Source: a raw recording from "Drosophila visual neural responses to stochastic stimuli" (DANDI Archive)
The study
The authors image motion-detection neurons in the optic lobe of living Drosophila by two-photon microscopy during visual stimulation. They alter ion channel expression in single upstream cell types to ask how input timing sets the speed tuning of the direction-selective T4 (light edges) and T5 (dark edges) cells.

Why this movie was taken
It is one of many recordings, from a female apparently serving as a genetic control (label T4T5_GC6f_Mi1: Mi1 driver, no manipulation). T4 and T5 express GCaMP6f, brighter when calcium rises (excitation 930 nm). Left: fluorescence, fixed contrast. Right: dF/F against each pixel's 25th percentile in this clip, from -36.4% (black) to +220% (white), dim pixels damped. The clip covers 0 to 59.69 s: raw frames 1-780 of 11199, four averaged per frame (about 0.31 s each), smoothed by 1 px. Times assume 13 Hz; a 3 Hz header is taken as an error. Stored frames appear already motion-corrected, so black margins and jumps can occur; bleaching is uncorrected. Horizontal stripes or uniform flicker are probably stray stimulus light. Scale, stimulus identity and stimulus times are not given; orientation may be rotated or mirrored. No structures are labelled. The clip was not chosen for its content and may be uneventful.

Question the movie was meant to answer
Does calcium-dependent fluorescence in T4 and T5 change during this control recording, and if so where and when?

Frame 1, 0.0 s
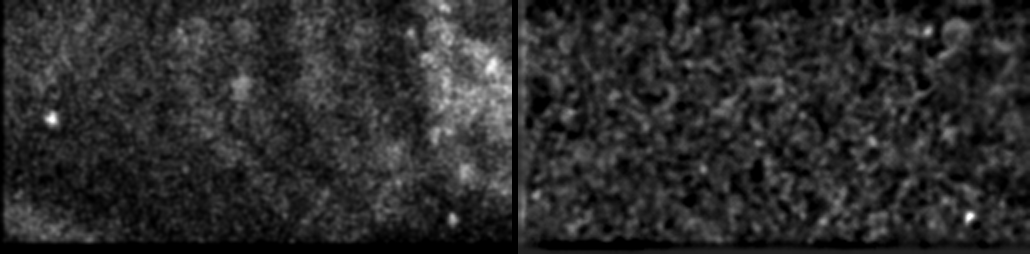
The GCaMP6f here reports calcium in T4 and T5, the first direction-selective cells of the fly's motion pathway. From other work, T4 dendrites in medulla layer 10 compare signals from neighbouring columns carried by ON cells such as Mi1 and Tm3, with delayed and inhibitory inputs alongside. T5 dendrites do the same for dark edges in lobula layer 1. Both send axons to the lobula plate, where each of four layers holds terminals preferring one of four directions (PMC5582866). Motion in the preferred direction depolarizes a cell, opens voltage-gated calcium channels and brightens the sensor. The wider study asks whether the timing of upstream cells sets speed tuning; this control fly, with Mi1 unmanipulated, should show the normal response.

The dim neuropil is arranged in roughly parallel, arching bands, almost certainly lobula plate layers filled with T4/T5 terminals. The brighter flank beside them, with round unlabelled holes, is probably the cortex, where T4 cell bodies lie (PMC6797552). Nearly all of this tissue is near resting calcium: dF/F is fine speckle, mostly photon noise, and the flank is bright because it holds much sensor. One isolated spot below the flank stands above its baseline, but it lies in dark, unlabelled space, where a tiny displacement gives the same effect, so it is not good evidence of activity.

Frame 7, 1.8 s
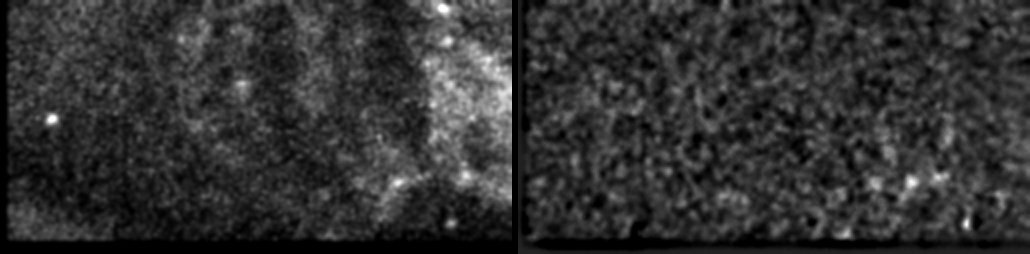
A small group of T4/T5 processes has begun to load calcium, the first localized rise in this recording. It lies at the lower ends of the bands nearest the bright flank. GCaMP6f is near baseline there until about 1.2 s. By 1.5 s two neighbouring spots stand out, and by 1.8 s the middle one is stronger and a third, farther from the flank, has joined the row. The spots hold their positions as they brighten, and the rise is also clear in raw fluorescence, while most of the neuropil and the far bright spot stay flat. Local calcium entry therefore fits better than a shift of the whole tissue.

The spots are probably axon terminals or the neurites feeding them, since T4/T5 dendrites lie in other neuropils. The row runs across the bands rather than along one, so it may join cells of more than one directional subtype that share a small part of the visual map. Its staggered growth is therefore not the pattern expected of an edge sweeping through one layer. The spot below the flank stays above baseline without a distinct transient, weakening any reading of it as a brief response.

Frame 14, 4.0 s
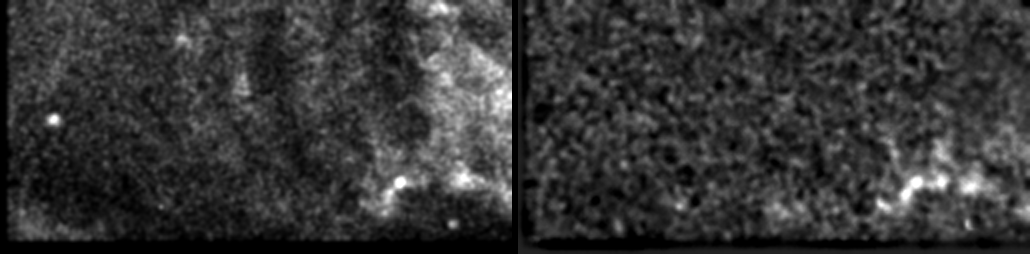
The T4/T5 processes at the lower end of the bright flank carry a stronger, wider calcium signal, and their response is sustained rather than flickering. The central bead has stayed raised in raw fluorescence since about 1.5 s, with only a shallow sag near 2.8 s, and it climbs again from 3.1 s. By 4.0 s a beaded row forms a nearly continuous band. GCaMP6f decays within several hundred milliseconds in other neurons, so more than two seconds of unbroken signal implies continued or repeated calcium entry, probably from ongoing synaptic drive. The beads are probably terminals and fine neurites of several cells.

From 3.1-3.4 s, neighbouring flank tissue and a separate patch farther inward, at the lower end of the band farthest from the flank, also rise. The response thus reaches the lower ends of several bands at once. The beads brighten in place without a steady sweep, which does not resemble an edge crossing one directional layer.

The spot below the flank alternates between bright-dark pairs and crescents, so slight tissue displacement explains it better than calcium.

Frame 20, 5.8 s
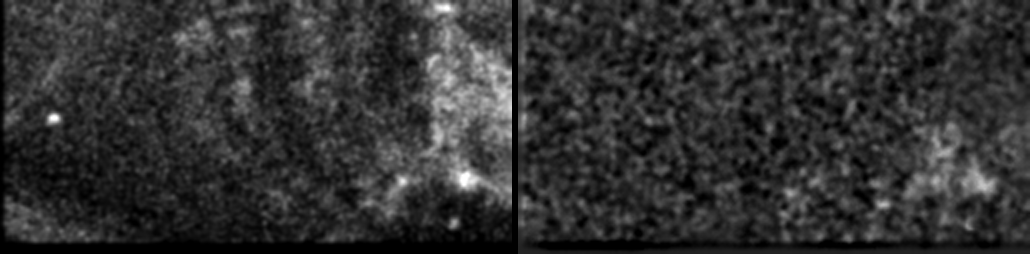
The drive to these T4/T5 processes holds until about 4.9 s and then wanes, so the response ends as a graded, staggered decline. The beaded row stays high from 4.0 to 4.9 s, with the flank-side cluster strengthening last and peaking at about 5 s. The inner beads then lose roughly 40% of their rise by 5.2 s and fall in steps to less than half by 5.8 s. The flank-side cluster still holds well over half of its peak at that time, together with the neuropil just above it.

This fall is spread over about a second, slower than GCaMP6f unbinding alone requires, so synaptic drive probably weakened gradually or ended at different times in different terminals. The separate inward patch, resolved into spots at 4.3 s, fades after 5.2 s, only slightly ahead of the central beads. The bead next farthest from the flank peaked earlier, near 3.1 s. An inward-to-flank order is therefore weak, and it runs across the bands, which separates directional subtypes as much as it maps visual space. Most other neuropil stays flat, so the response remains local.

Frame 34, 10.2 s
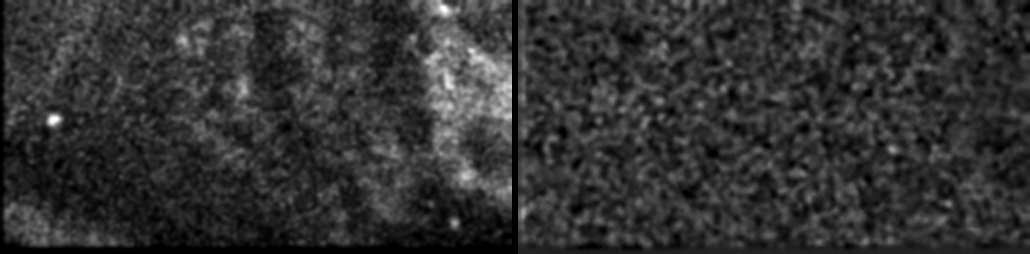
The T4/T5 processes at the lower end of the bright flank return to resting calcium in two phases, and by 10.2 s the response is nearly over. The inner beads have lost almost all of their rise by 6.5 s, whereas the cluster on the flank's lower rim still carries over half of its peak at 7.4 s and about 40% at 8.6-9.2 s, before fading close to the noise by 10.2 s. Its raw fluorescence falls too, while the far bright spot stays steady, so loss of focus is an unlikely cause.

A tail of several seconds far outlasts the few hundred milliseconds that GCaMP6f normally needs to release calcium. If the flank is the cell-body cortex, this cluster may be cell bodies or thick neurites, whose larger volume is cleared slowly by pumps at the membrane. Weak continuing synaptic drive would give the same tail. The neuropil just above is also slightly raised at 7.4 s. No new site joins, which suggests that effective input has stopped for now.

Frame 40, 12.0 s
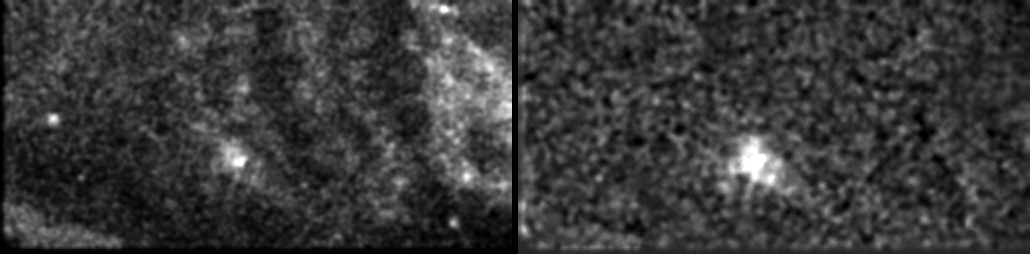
A new group of T4/T5 terminals has switched on in the band farthest from the bright flank, while the flank-side cluster stays at rest, so the stimulus now drives one lobula plate layer. The band is quiet until 11.1 s. A faint calcium rise appears at its lower end at 11.4 s, by 11.7 s a stronger patch lies farther up it, and by 12.0 s the peak has moved on again, also bright in raw fluorescence, with a weaker trail behind.

Landmarks hold their positions, so tissue movement does not explain this shift. Neighbouring cells recruited in sequence, as a moving edge crosses their receptive fields, fit best, with the trail being calcium still clearing from the first cells. The uniform background light is also climbing, even over unlabelled tissue, as it would if a light edge were filling the screen; a light edge would drive T4 rather than T5 (PMC5582866). In two other control flies the corresponding band lights up in the same order at about the same time, which ties the wave to the stimulus rather than to spontaneous activity.

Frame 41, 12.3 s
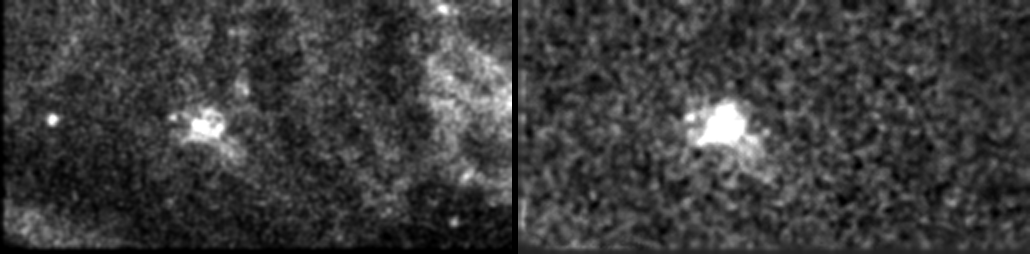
The wave of T4/T5 activity has moved on to the next processes, still away from the bright flank, and is recruiting more of them or driving them harder. At 12.3 s GCaMP6f is brightest just beyond the 12.0 s site, over a larger patch that reaches the dF/F display ceiling, so its true peak is unknown. Small separate spots also appear ahead of it, probably neurites of the next cells to respond.

The 12.0 s site has already dropped to a weak trail within about 0.3 s. That is near the limit of GCaMP6f's decay, so those processes probably had only a brief calcium influx, unlike the sustained response at the flank. The far bright spot and the flank hold their positions, which argues against tissue movement.

This further step strengthens the reading of an edge crossing neighbouring receptive fields, although separate flashes in sequence could produce the same order.

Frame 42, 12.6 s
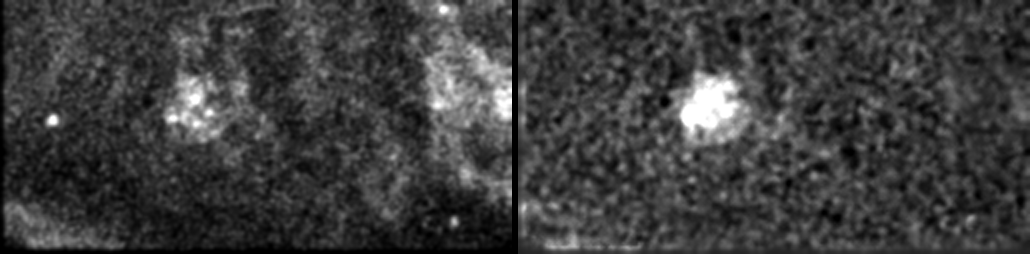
The T4/T5 activity wave advances again along its band, and calcium entry is now shared among many fine processes instead of one intense core. By 12.6 s the leading side has filled in: the small spot ahead of the 12.3 s patch is now part of a broad cluster at the dF/F ceiling, which supports the earlier guess that it belonged to the next cells to respond. In raw fluorescence the cluster resolves into separate beads, less intense than the previous core, probably individual axon terminals of several neighbouring cells.

Behind the front, the 12.3 s core has lost about half of its rise and the older trail has nearly merged with the noise, so each site again seems to receive only a brief calcium influx. The isolated bright spots hold position, so tissue movement is unlikely. Sequential drive across the visual map, probably by a moving edge, remains the best reading, though serial flashes are not excluded.

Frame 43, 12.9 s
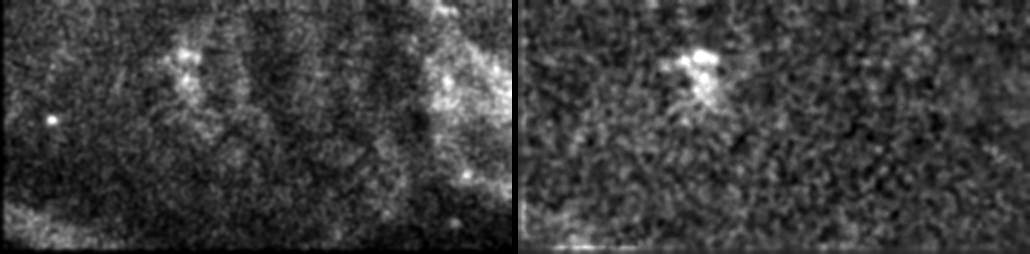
The T4/T5 response narrows as it moves on, with fewer terminals now loading calcium. The 12.6 s cluster loses about 60% of its rise within 0.3 s, so its calcium influx was brief, like that of the earlier sites. Just beyond its former border, two or three beads that were only slightly raised now respond strongly and also brighten in raw fluorescence. A weaker beaded strand links them to the surviving part of the old cluster; it could be one branching neurite or terminals of several cells.

This step runs mainly parallel to the bright flank, whereas the first ones led away from it, but the wave has not changed course. The band itself arches here, and the active sites have followed it at a nearly constant pace since 11.7 s. Because each lobula plate layer is a bent sheet carrying a map of visual space, a single straight sweep of an edge would trace just such a curve. The far bright spot stays put, so tissue movement does not explain the shift. The smaller response suggests that drive is weakening, or that fewer responsive terminals lie in this plane.

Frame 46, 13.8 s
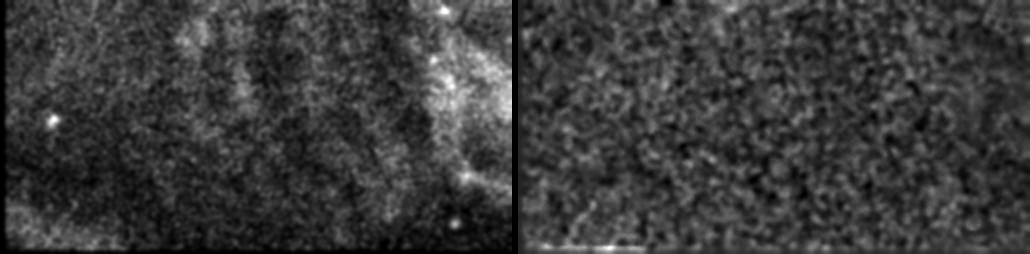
The T4/T5 wave leaves the sampled part of its layer, about 2 s after it began, and the last terminals return toward resting calcium. At 13.2 s the beaded strand has faded and only the leading beads stay at the dF/F ceiling; they lose most of their rise by 13.5 s and are near the noise by 13.8 s.

Activity also continues farther along the same band. A patch beyond the leading beads rises at 13.2 s, and by 13.5 s another at the upper border of the field has joined it; both are weak but clearly above the noise, also in raw fluorescence, and are still fading at 13.8 s. The wave is therefore carried out of the field along the layer's own axis rather than simply stopping, as expected of an edge that keeps moving through the map.

The main sites lose half or more of their calcium signal per 0.3 s, close to GCaMP6f's own decay and unlike the seconds-long tail at the flank, so each cell probably had only brief drive. The flank stays at rest.

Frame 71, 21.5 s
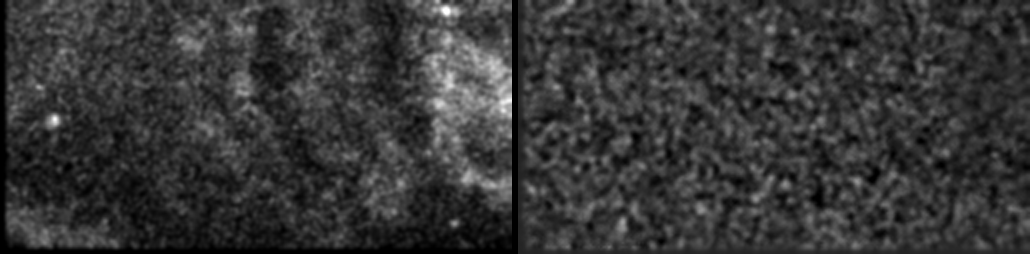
Most T4/T5 terminals stay at resting calcium for nearly 8 s, and the path of the wave shows no rebound. The background light remains high and steady through this period, so the screen has probably stayed bright after the edge passed. The silence then makes functional sense: these cells report motion, and a bright but static field gives them nothing to compare between neighbouring columns.

One modest exception stands out. A small group of terminals near the upper end of the next band toward the flank is raised by about a third from roughly 14 to 17.6 s, then returns to its earlier level, while the rest of that band stays flat. Such a fixed, seconds-long rise is unlike the travelling wave, and may be weak local drive or spontaneous input.

The flank's raw fluorescence stays high while its dF/F stays flat, which fits densely packed sensor rather than ongoing activity. The strip exactly along the lower border comes and goes like an alignment effect, and the spot below the flank again varies as slight tissue displacement would make it.

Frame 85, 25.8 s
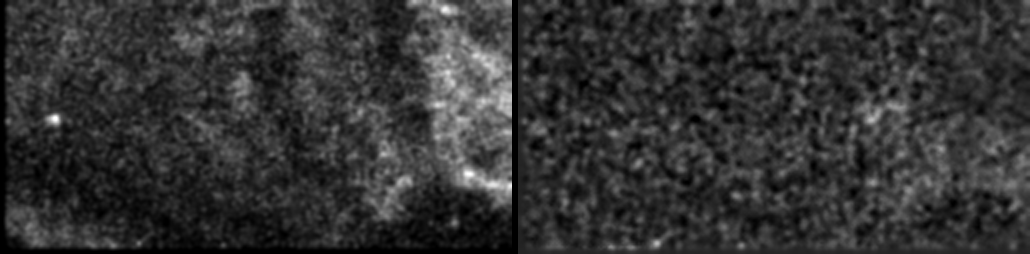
The T4/T5 terminals leave their silence with a weak calcium rise scattered over several bands, just as the background light falls. A darkening screen suggests a dark edge, which would drive T5 rather than T4 (PMC5582866). Terminals at the upper end of the second band from the outer side brighten from about 22.5 s, hold for roughly 2.5 s in place, also in raw fluorescence, and are gone by 25.8 s. In the outermost band a lower patch rises at 24.3 s and an upper patch is strongest at 24.6-25.2 s. Bands near the flank and the flank's lower end rise from about 24-25 s and persist at 25.8 s.

The step up the outermost band has the same direction and place as the 11-13 s wave, and in another control fly a strong wave climbs the corresponding band at this time. A weak T5 response to the same direction of motion therefore fits. The shift from inner bands to flank is instead a change between layers, so it does not show motion in the opposite direction.

The tissue moves slightly around 23-24 s, but the spot at the lower border, at the lower end of the second band, stays raised from 23.1 to 24.6 s, longer than the movement readily explains.

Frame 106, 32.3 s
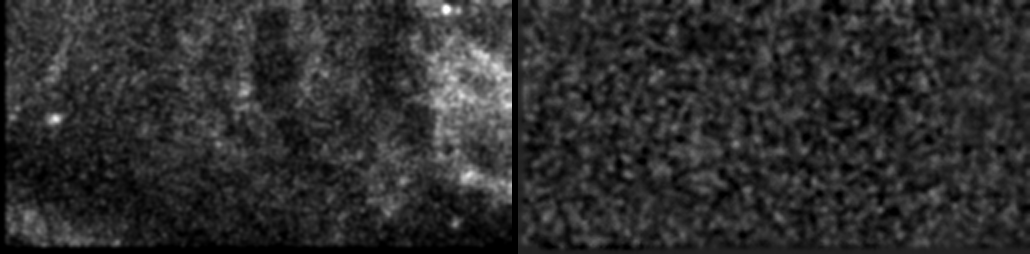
The weak drive ends in the bands nearest the flank and in the flank itself, and the sampled tissue then returns to near-resting calcium. At 27.1 s GCaMP6f is modestly raised along a band beside the flank, and stronger patches stand out within its lower part. By 28.0 s most of that band has faded, while the flank's lower rim keeps a slowly shrinking residue. The flank keeps only a faint glow at 28.9 s, and no clear rise is left by 31.4-32.3 s.

These late sites lie in different layers from the earlier ones, so their order cannot be read as an edge crossing one visual map. They may be cells of other directional subtypes with weak or poorly matched drive. In the flank, slow clearance from cell bodies or thick neurites could also delay the signal, as in the seconds-long tail after the first response. The background light has now settled at a low level, and the quiet terminals again fit a static, this time dark, screen.

A thin neurite-like strand above the far bright spot comes and goes in raw fluorescence without a clear dF/F rise, so slight focus drift is more likely than activity there.

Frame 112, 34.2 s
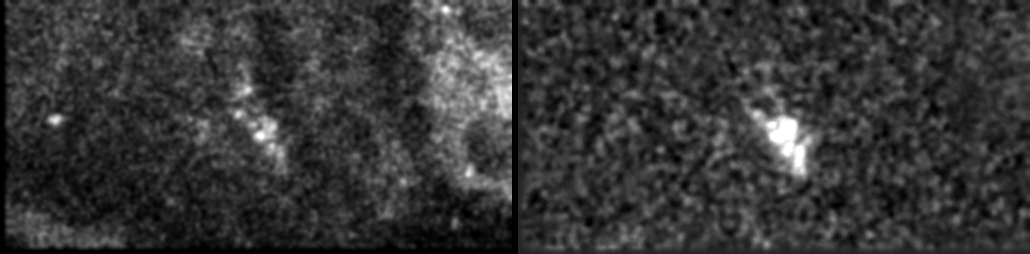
A second strong wave of T4/T5 activity now runs down the band next to the one used at 11-13 s, in the opposite direction. The tissue is quiet until 32.6 s. Processes at the upper border load calcium at 32.9 s, beads below them follow at 33.2 s, and a single bead farther along dominates at 33.5 s. By 33.8 s the signal is weaker but shared with new beads ahead, and by 34.2 s these form a diagonal cluster at the dF/F ceiling, while the 33.5 s bead has largely faded.

The path bends because the band bends. Raw fluorescence follows the same order and the far bright spot hardly moves, so tissue movement does not explain it. Neighbouring lobula plate layers prefer opposite directions along one axis, so an edge moving the other way should drive exactly this neighbour. Background light climbs again during the wave, which again suggests a light edge and T4 cells.

In the outermost band a patch near the upper end peaks briefly at 33.5 s, without a clear wave of its own, perhaps a poorly matched direction. The flank shows no clear response.

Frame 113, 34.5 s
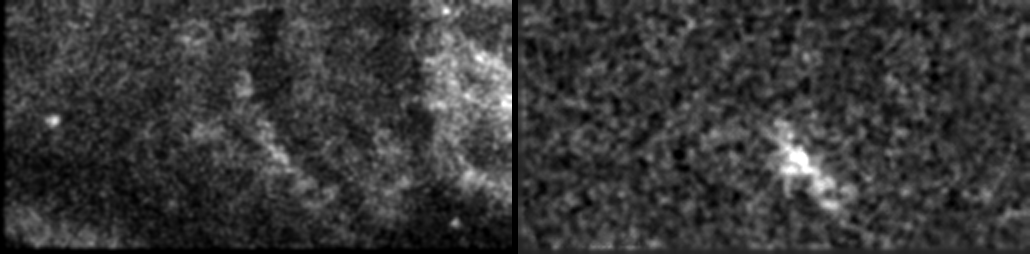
The second T4/T5 wave keeps travelling down its band toward the lower end of the flank, but the terminals at its front now load less calcium. The main cluster of 34.2 s loses about half of its rise within 0.3 s, so its influx was again brief. The elongated bead that was at its leading end now lies within the strongest patch, and several beads that were near baseline respond more moderately ahead of it. In raw fluorescence the separate intense beads give way to a dimmer, more continuous strand, consistent with calcium spread over more terminals.

The far bright spot shifts only slightly, much less than the active front, so tissue movement cannot explain the advance. Activating the next cells before the previous ones have fully cleared fits an edge crossing overlapping receptive fields, and the steady pace along the layer makes separate flashes less likely. Weaker beads ahead may be cells just beginning to respond, or poorly matched to the stimulus. The flank still shows no clear rise.

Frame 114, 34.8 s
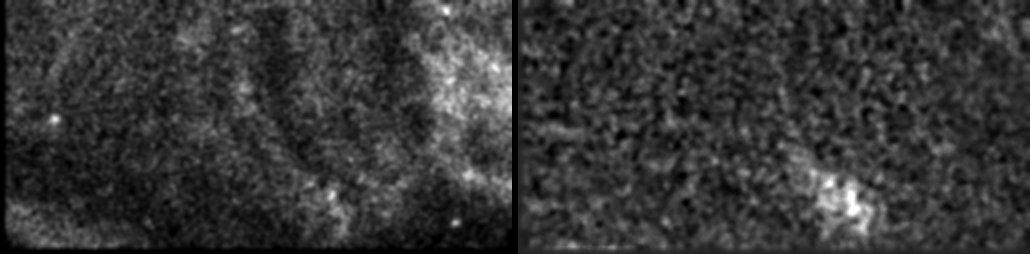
The T4/T5 wave has passed to the next terminals along its band, and those that were only weakly active now carry the strongest calcium load. A faint bead ahead of the 34.5 s core has grown into an elongated patch at the dF/F ceiling, with further raised processes beyond it toward the lower border. This supports the earlier guess that the weaker beads were cells just beginning to respond, rather than cells poorly matched to the stimulus. The nearer leading beads stay moderately raised, while the old core drops to a faint trail within about 0.3 s, so influx at each site is again brief.

Raw fluorescence also brightens as separate beads at the new site, probably axon terminals of several cells. The wave has moved at a nearly constant pace that matches the 11-13 s wave to within a few per cent, in the opposite direction and in the neighbouring band. One edge speed, shown in two opposite directions to cells of two opposite preferences, would explain both. The far spot barely shifts, so drift cannot explain the advance. The flank remains at rest.

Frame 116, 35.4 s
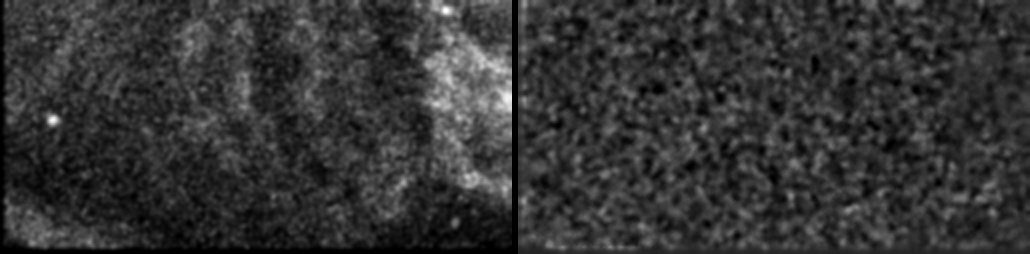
The second T4/T5 wave ends, and its last processes return to resting calcium within about 0.6 s. At 35.1 s most of the 34.8 s cluster has lost its rise. A weaker, smoother patch remains at its leading side, nearest the lower border, and one small bead lingers behind it. By 35.4 s both have merged with the noise and raw fluorescence there is dim again.

The trailing part clearing before most of the leading part continues the wave's order and fits an edge moving on. No new processes respond ahead, however, so the recording cannot show whether the stimulus stopped or its path left the sampled tissue. At roughly 2.5 s with rapid clearance, this wave resembles the 11-13 s one, which suggests similarly brief drive at each site.

The flank's texture changes and the far bright spot smears at 35.1 s, so slight movement may have sharpened the decline, but resting neuropil remains visible at 35.4 s, which favours real calcium clearance.

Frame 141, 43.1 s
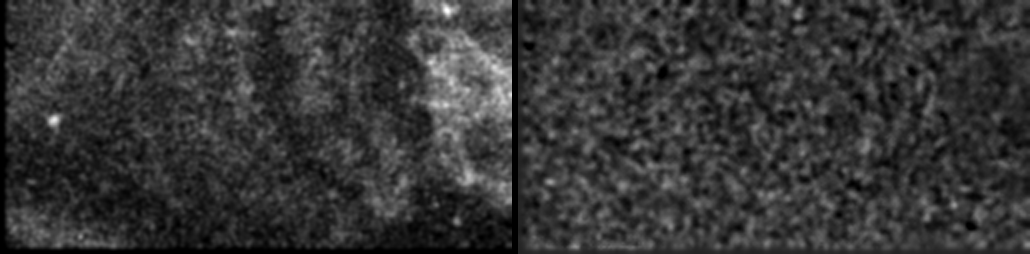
The T4/T5 terminals stay at resting calcium for nearly 8 s after the second wave, with no convincing response in any band or in the flank. The paths of both waves return to noise-level dF/F with no rebound or slow tail, so the cells carry little residual drive once their input stops. The dense flank again looks bright in raw fluorescence without a matching rise, which supports resting sensor rather than activity there.

The background light rises to a plateau by about 37 s and then stays high, as it did after the 11-13 s wave. The screen is therefore probably bright and static again, so the cells are silent because nothing is moving, not because the screen is dark. Two strong waves, each followed by a steady bright period, suggest that light edges are shown as separate sweeps, although stimulus times are not available to confirm it.

A slight haze in the inner neuropil at 37.8 s does not persist. Faint strands beside the flank at 43.1 s barely exceed the noise and accompany a change in the flank's border, so slight tissue movement is as likely as calcium.

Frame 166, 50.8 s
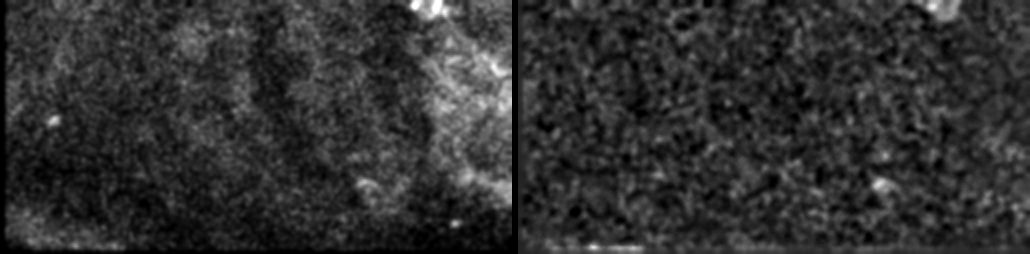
The T4/T5 processes stay at resting calcium until about 48 s, and then a small group near the lower end of the flank loads calcium briefly. A bead there begins to rise at about 49 s, peaks at 50.2-50.5 s in both dF/F and raw fluorescence, and is already weaker at 50.8 s. It occupies the place of one of the inner beads of the sustained response in the first seconds, so the same process is probably driven again, more weakly. The background light falls between about 46 and 50 s, suggesting that a dark edge has just passed; yet no wave crosses the bands, unlike the strong response to each light increase, so T5 drive in this plane seems weak.

A larger cluster at the upper border beside the flank also rises from about 49.5 s and is intense by 50.8 s. The bright spot touching it does not brighten, and the lateral shifts are small, so calcium entry is the better explanation, although the cluster is cut by the field's edge and a focus change cannot be excluded. Single tiny spots in the inner neuropil at 44.3 and 45.5 s do not persist, so they are probably noise.

